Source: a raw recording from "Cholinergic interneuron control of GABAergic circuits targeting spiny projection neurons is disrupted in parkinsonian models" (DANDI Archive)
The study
The authors ask how striatal cholinergic interneurons control GABAergic circuits targeting spiny projection neurons, in healthy mice and mouse models of Parkinson's disease.

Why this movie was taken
It is one of many repeated trials, from control and Parkinson's-model mice, collected to measure electrically evoked acetylcholine release; it was not chosen for what it shows. This is a control male C57BL/6 mouse (mouse 2, slice 2, field 4, trial 1). Striatum in a live 280 µm sagittal slice is imaged by two-photon microscopy (920 nm). GRAB-ACh3.0 is a membrane sensor that brightens when it binds extracellular acetylcholine. Left: fluorescence, fixed contrast. Right: dF/F against the 3 s before the pulse, from -20% (black) to +150% (white). The field is a disc 50 µm across; the corners and central dot are unscanned. The clip runs 0 to 7.552 s (148 frames, about 0.05 s apart). One electrical pulse is logged at 4.95 s, from a bipolar electrode outside the field, leaving about 2.6 s afterwards. Frames are smoothed over three frames and in space, so onset is slightly blurred and flicker is photon noise. Motion and bleaching are uncorrected. This trial's drug condition is not given.

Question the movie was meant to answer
Does sensor fluorescence change around a single electrical pulse, and if so when, where and by how much?

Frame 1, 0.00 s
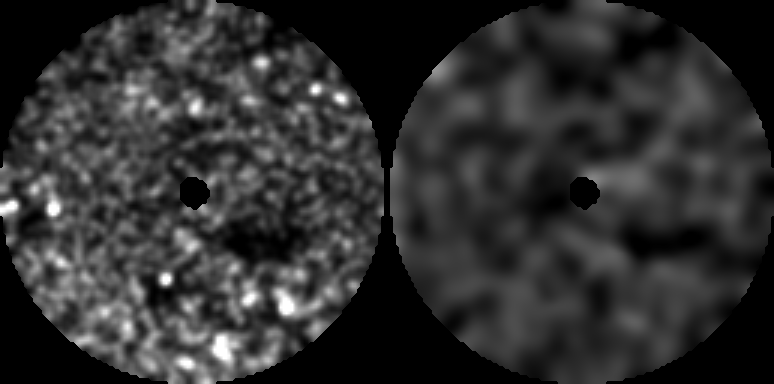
The striatal neuropil is at rest here, nearly five seconds before the pulse, with no sign of organised acetylcholine release. From other work, striatal acetylcholine comes mainly from cholinergic interneurons, a percent or two of the neurons, whose dense axons fire tonically and release transmitter among spiny projection neuron dendrites and GABAergic interneurons. Acetylcholinesterase breaks it down quickly, so its level follows the balance of release and hydrolysis. GRAB-ACh3.0, built on a muscarinic receptor, reports that level outside the cells. The pulse should excite cholinergic axons directly, and probably dopaminergic, glutamatergic and GABAergic fibres too, testing how much acetylcholine a near-synchronous volley releases and how fast it clears.

The sensor marks a fine-grained mesh that fits tightly packed membranes of thin neurites. The dark gap below centre is probably a cell body, vessel or fibre bundle that excludes sensor; the bright puncta may be sensor-rich membrane or autofluorescent granules, and resting brightness alone does not identify release sites. Averaged over the field, the sensor sits about 12% above its pre-pulse baseline. With scanning only just begun this is probably unbleached sensor, though a higher tonic acetylcholine cannot be excluded. A single frame's mottling cannot be told from photon noise, and tonic acetylcholine is folded into the baseline and cannot be measured here.

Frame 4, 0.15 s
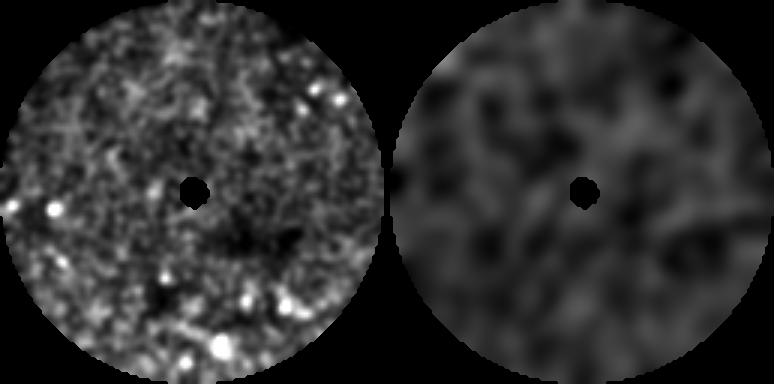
Acetylcholine around these neurites stays at its resting level, with no release event visible over this 0.15 s. The faint dF/F patches beside the central dot and toward the edge of the field fade and re-form elsewhere from one frame to the next. That favours photon noise over transmitter: in other work GRAB-ACh3.0 takes roughly a tenth of a second to brighten and longer to dim, so a real local release should persist in one place across several frames.

Cholinergic axons may still be firing spontaneously, as these interneurons usually do in slices, but scattered release offset by acetylcholinesterase would probably merge into a steady background that this baseline-subtracted measure cannot show. Most of the bright puncta and the dark gap keep their positions, so they are probably fixed structures, and the tissue is holding still enough to give a usable baseline before the pulse.

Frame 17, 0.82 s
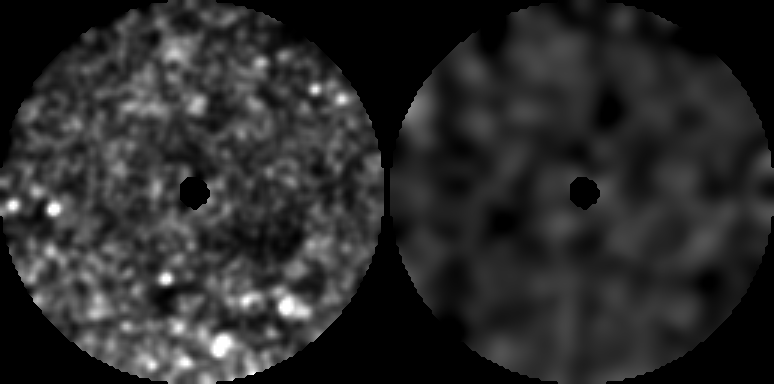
No organised acetylcholine release stands above noise, but the sensor dims across the whole field, from about 11% to 6% above the pre-pulse baseline between 0.15 and 0.82 s. A smooth, shared decline just after scanning starts is probably bleaching; falling tonic acetylcholine could look the same and cannot be excluded. Brief dF/F patches appear to one side of the centre at 0.26 s and against the central dot at 0.51 s, but neither holds its place and strength in the frames about a tenth of a second later. This fits photon noise better than transmitter, although a very small, brief release cannot be excluded.

The interval is long enough to be informative: cholinergic interneurons in slices typically fire at one to several spikes per second, so axons crossing this field could well have fired. The absence of a field-wide rise suggests that no large, synchronous volley occurred. Single spikes in scattered axons probably release too little, too locally, to detect before diffusion and acetylcholinesterase remove it.

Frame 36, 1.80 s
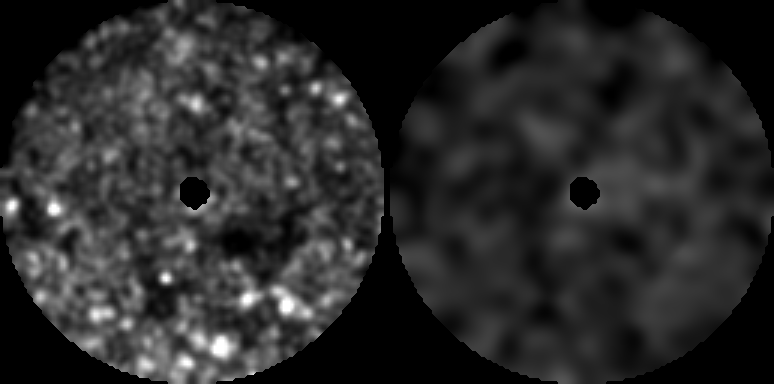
Extracellular acetylcholine around these neurites shows no release event or pause for another second; the field-average signal stays roughly 3-7% above the pre-pulse baseline. Small dF/F rises near the edge of the field at 1.13 and 1.49 s, and dips beside the central dot at 0.98 and 1.34 s, are gone by the next frames shown, so they look like photon noise rather than local release or a drop in tonic acetylcholine.

In intact animals, thalamic and other inputs can make cholinergic interneurons burst or pause together. A slice cuts many of those inputs, so the surviving interneurons probably fire on their own pacemaker rhythms, out of step, which would help explain the lack of a field-wide signal. The main bright puncta and the dark gap persist in place, giving no sign of substantial tissue movement, and the early dimming of the sensor has slowed.

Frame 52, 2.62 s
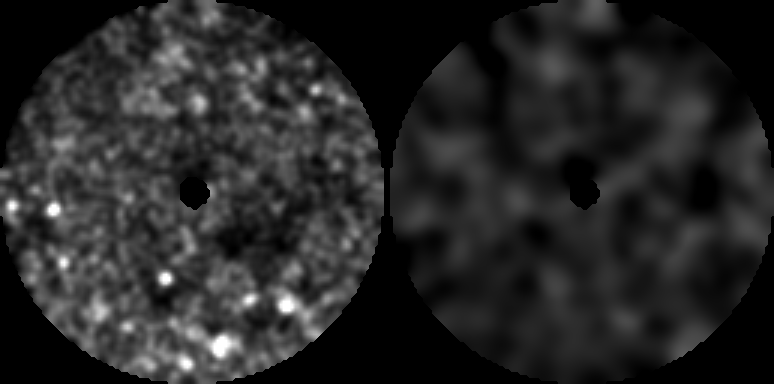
Extracellular acetylcholine shows no release event or pause over this interval, while the sensor keeps dimming slowly, from about 5% to 1% above the pre-pulse baseline. The strongest dF/F patches, at the upper edge of the field at 1.95 and 2.36 s, fade by the next frames shown, about a tenth of a second later. They lie where resting fluorescence is dim, so a few extra photons make a large fractional change. The dip against the central dot at 2.62 s is no larger than earlier flicker.

From about 1.95 s the tissue is also supplying the baseline for dF/F, so a steady tonic level is set near zero by definition. The earlier frames fall outside that window and were up to 12% brighter, so a slow shift is present; its smooth course, fastest at the start of scanning, favours bleaching over changing tonic acetylcholine without proving it. In other work, tonic acetylcholine acts on muscarinic autoreceptors that restrain further release; if that happens here, it would influence how much the terminals release to the pulse, but these frames cannot show it.

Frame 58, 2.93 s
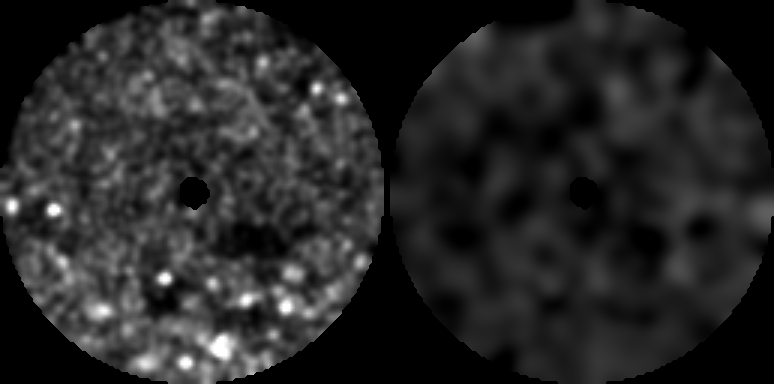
Extracellular acetylcholine stays at its resting level, with no release event or pause standing out from noise. A faint dF/F band reaching the edge of the field at 2.72-2.77 s breaks up by 2.83 s, and a small spot nearby, brightest at 2.88 s, has faded at 2.93 s. Each spans about two frames, but three-frame smoothing can stretch one chance cluster of photons that long, so such brief persistence is weak evidence for transmitter. Release from one or a few varicosities cannot be ruled out, but it would need to recur at the same place to be convincing.

The dark gap and a smaller one beside a bright punctum look sharper by 2.93 s, while the main puncta hold their positions. This is probably noise or a slight focus shift rather than acetylcholine falling locally, since neither gap develops a sustained dF/F decrease. The terminals remain about two seconds from the pulse.

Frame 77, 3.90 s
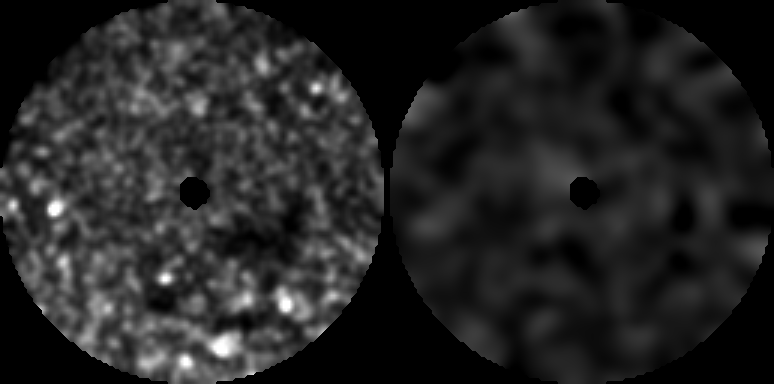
Extracellular acetylcholine stays at its resting level for another second, with no sustained release event or pause visible. Next to the central dot, dF/F dips at 3.75 s and is mildly raised at 3.90 s. A swing that small, reversing within 0.15 s and matched by flicker elsewhere, fits photon noise better than acetylcholine falling and then being released.

The lack of a field-wide rise also bears on the GABAergic circuit. In other work, synchronous cholinergic firing excites some striatal GABAergic interneurons through nicotinic receptors, and these inhibit spiny projection neurons. Nothing here suggests such a volley arising spontaneously, although scattered spikes could still act locally, unseen.

The dark gap that looked sharper at 2.93 s is blurred again, and a punctum at the edge dims and recovers before dimming again, which supports noise or slight focus shifts rather than local acetylcholine changes. The terminals are about a second from the pulse.

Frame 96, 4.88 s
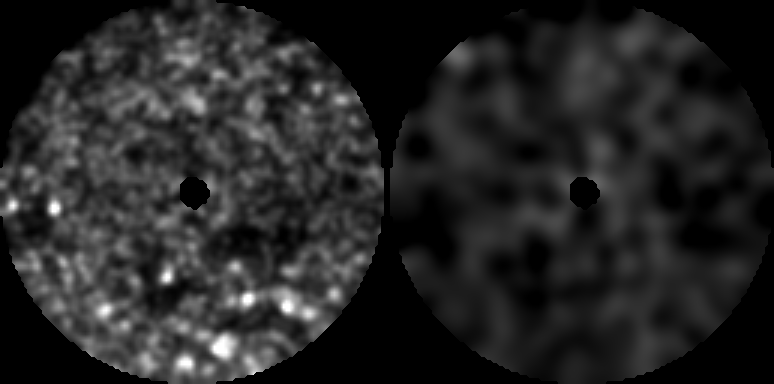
Extracellular acetylcholine is still at its resting level just before the pulse, about 0.07 s away, and no sustained release event or pause is visible. The mild dF/F rise beside the central dot at 3.90 s is gone by 4.06 s. The faint patches around the dot at 4.88 s are no stronger than earlier flicker. A small rise at the dim edge of the field at 4.73 s is still present but smaller at 4.88 s. Sensor signal is weak there, so noise remains likelier than local release.

The cholinergic terminals therefore enter the test without a visible preceding volley. That matters because, in other work, a recent burst of release depresses the next response through vesicle depletion and muscarinic autoreceptors. Unseen tonic firing could still set some of that restraint. The main puncta and dark gap stay in place, so a rapid, field-wide rise after the pulse would be hard to explain by tissue movement or ongoing drift.

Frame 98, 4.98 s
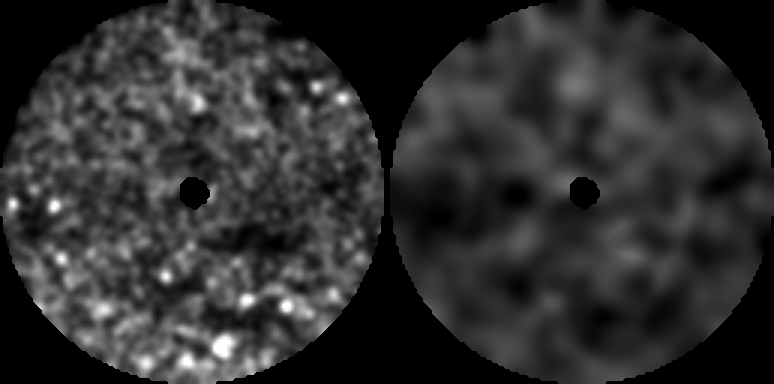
The cholinergic axons have fired to the pulse at 4.95 s and acetylcholine is already rising across the neuropil. The field-average signal, about 1% below baseline just before, stands near 11% above it at 4.98 s, a step several times larger than the pre-pulse fluctuation. Individual patches still flicker as strongly as this, so the release is clearest as a general lift of the mesh. It is uneven: the half of the field away from the dark gap has risen about 15%, the half containing the gap about 8%.

A patch away from the central dot strengthens from 4.88 to 4.98 s, and a spot against the dot peaks at about 4.93 s. Three-frame smoothing carries some post-pulse signal into those two frames, so their early appearance does not show that release preceded the stimulus, nor does it exclude evoked release at these places.

In other work, vesicles fuse within milliseconds of a spike, whereas the sensor takes tens of milliseconds or more to brighten, so the sensor probably sets the slope seen here. A near-synchronous volley along many cholinergic fibres is the likeliest source. The puncta stay in place, so tissue movement does not explain the rise.

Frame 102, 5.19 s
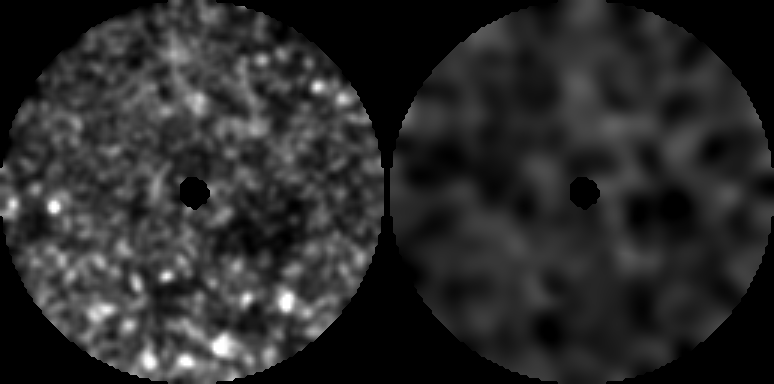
The cholinergic axons have produced a brief, field-wide acetylcholine transient. The average signal peaks at 5.03 s, about 13-14% above its level just before the pulse, and has roughly halved by 5.19 s. It covers most of the neuropil but is uneven, peaking near 18% in the half away from the dark gap and near 9% in the half containing it, with a local bright area just below the central dot at 5.03-5.09 s. Varicosity density, axon recruitment or working sensor could differ across these few tens of micrometres; the signal does not say which.

Clearance begins within a tenth of a second or so of the peak. Diffusion away from release sites and hydrolysis by acetylcholinesterase probably both contribute; in other work, slowing hydrolysis lengthened GRAB-ACh3.0 transients in striatal slices without much change in peak after a single pulse (PMC13449880). The fast decline here therefore gives no hint of inhibited acetylcholinesterase. The modest peak could mean that few local axons were recruited, that each released little, that sensor expression is low, or that a drug partly reduced the response, but not that release or the sensor was fully blocked.

The dark gap looks broader by 5.19 s, with dF/F dips along its margin, more likely noise or a slight focus shift than falling acetylcholine.

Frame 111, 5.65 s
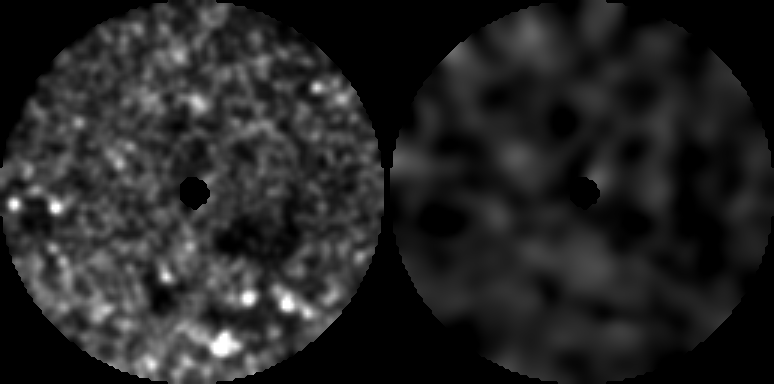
Evoked acetylcholine finishes clearing in this interval. The field-average signal falls from about 5% above baseline at 5.19 s to 2-3% at 5.34-5.45 s, and reaches its pre-pulse level by about 5.55 s, 0.6 s after the pulse. The decline is smooth apart from a small shoulder near 5.45 s that is within the flicker. The sensor's own unbinding can only lengthen the signal, so free acetylcholine probably fell at least this fast, through diffusion and hydrolysis.

A patch beside the central dot is raised at 5.24-5.29 s and again at 5.50-5.55 s, then is gone by 5.65 s. It is about as strong as the strongest chance patches before the pulse, so lingering or repeated local release is possible but noise stretched by smoothing is likelier.

In other work, a single cholinergic interneuron spike can pause neighbouring cholinergic interneurons for about 300 ms through intervening inhibition (PMC7547109). The signal settles at its pre-pulse level without a clear undershoot, but a dip of a few percent would be hard to see beneath the decaying transient. Some puncta dim while the dark gap sharpens, probably a slight focus shift.

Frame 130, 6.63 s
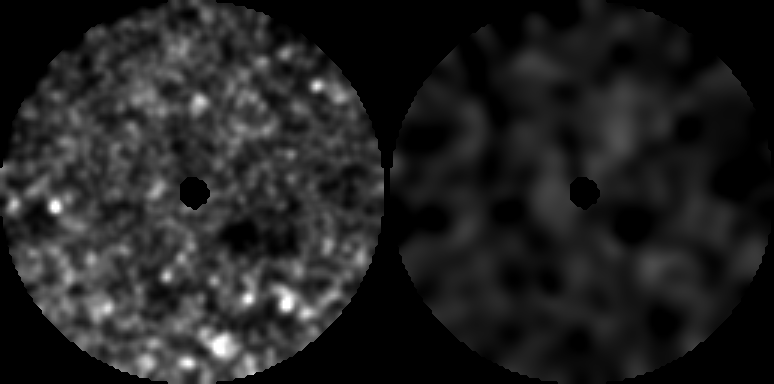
Extracellular acetylcholine stays near its resting level through almost 1.7 s after the pulse, with no second release event or rebound visible. The field-average signal slips a further 2-3%, from about -1.5% to about -4%, roughly continuing the slow dimming present before the pulse, so continued bleaching explains it more simply than a long cholinergic pause. A dF/F patch near the central dot at 5.96 s is gone by 6.16 s, when another appears to one side; that one fades by 6.32 s, and the weak rise at 6.63 s is not centred on the same spot. Release from a fixed varicosity should recur in one place, so these wandering patches favour noise.

In other work, cholinergic interneurons that pause together can fire a synchronised rebound (PMC7547109), raising acetylcholine again. The neuropil shows no such second rise, so the volley evoked by this pulse did not set off a detectable later wave of release here. Scattered spikes, or a few-percent change shared by the whole field, could still hide in the flicker and the drift.

Several puncta, including one near the dark gap, are dimmer by 6.63 s without spreading dF/F loss, probably noise or slight focus drift.

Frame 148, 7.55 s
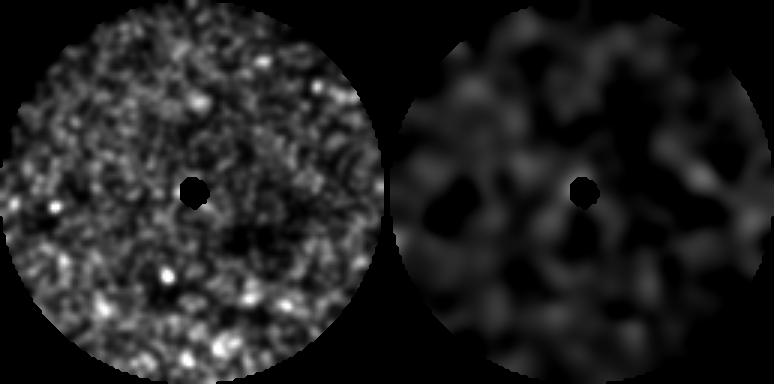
Extracellular acetylcholine ends the recording near its resting level, 2.6 s after the pulse, with no late release or rebound visible. The field-average signal lies about 4-6% below the pre-pulse baseline at the close, in line with slow sensor dimming; a small fall in tonic acetylcholine cannot be separated from it. dF/F rises recur around the central dot at 6.94, 7.24 and 7.55 s, but they shift from one side to another, unlike repeated release from one varicosity. The stronger peaks and dips at 7.55 s appear together in the last frame, where smoothing probably has fewer frames to average, so they are likely noise.

The neuropil therefore gave one modest acetylcholine transient to one pulse and then fell quiet. These terminals can release acetylcholine, the sensor here can report it, and the tissue cleared it within about 0.6 s. Why the response was small remains open: weak axon recruitment, low release, low sensor expression or a partial drug effect all remain possible, and repeated trials with the drug record would help separate them. Several puncta dimmed at 6.63 s are bright again by 6.78 s, supporting noise or focus drift as the cause of their dimming.

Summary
Striatal cholinergic interneurons fire tonically and release acetylcholine from dense axons, while diffusion and acetylcholinesterase remove it; in other work, their synchronous firing recruits GABAergic interneurons that inhibit spiny projection neurons. Here GRAB-ACh3.0 reports extracellular acetylcholine across 50 µm of neuropil. From 0 to 4.88 s no release event stood out: the field-average signal only declined smoothly from about 12% above baseline to about 1% below it, probably bleaching, with wandering dF/F patches that look like photon noise. After the pulse at 4.95 s, acetylcholine rose across most of the field by 4.98 s, peaked at 5.03 s about 13-14% above the level just before the pulse, halved by about 5.19 s and was back by about 5.55 s. No second release or rebound followed through 7.55 s. Puncta and a dark gap stayed in place, so movement does not explain the rise. The cholinergic terminals released acetylcholine and the tissue cleared it quickly; why the signal was modest cannot be told from this trial.

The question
Yes. Sensor fluorescence rises with the pulse. Onset falls at 4.93-4.98 s, as closely as 0.05 s frames and three-frame smoothing allow. The field-average peak at 5.03 s is about 13-14% above the preceding level, against a pre-pulse fluctuation of 1-2%; smoothing may blunt the true peak. The rise covers most of the neuropil but is larger in the half away from the dark gap (about 16% over the first four frames) than in the half containing it (about 9%). By eye it is easily lost in the local flicker. It is small for this dataset: another field from the same mouse rose about 48%, and two fields from another control mouse about 77-85%. One trial with no drug record and no receptor-block control cannot say whether recruitment, release, sensor expression or a partial drug effect limited it, but full block of release or of the sensor is unlikely.

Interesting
First, the sensor dims by about 12% over the first three seconds, with a time constant near 2 s. Other recordings also start several percent high, so bleaching or photoswitching at scan onset is likely and falling tonic acetylcholine less so. Confidence in the decline is high, in its cause moderate. Field-mean traces without stimulation, with and without a muscarinic antagonist that blocks the sensor, would test it.

Second, the evoked rise is uneven, and the difference between the two halves exceeds the variation seen without a pulse. Varicosity density, axon recruitment or the share of working sensor could differ locally. Confidence in the unevenness is moderate, from one trial. Averaging trials of this field, with labelled cholinergic axons, would show whether the pattern is fixed; a z-stack with cell, vessel and myelin markers would identify the dark gap.

Third, the brightest puncta stay in place and show no detectable dF/F rise when the neuropil around them brightens. They could be autofluorescent granules or internalised sensor that acetylcholine cannot reach, rather than release sites. Confidence is moderate, because there are only a handful. Applied acetylcholine and spectral imaging would distinguish these.

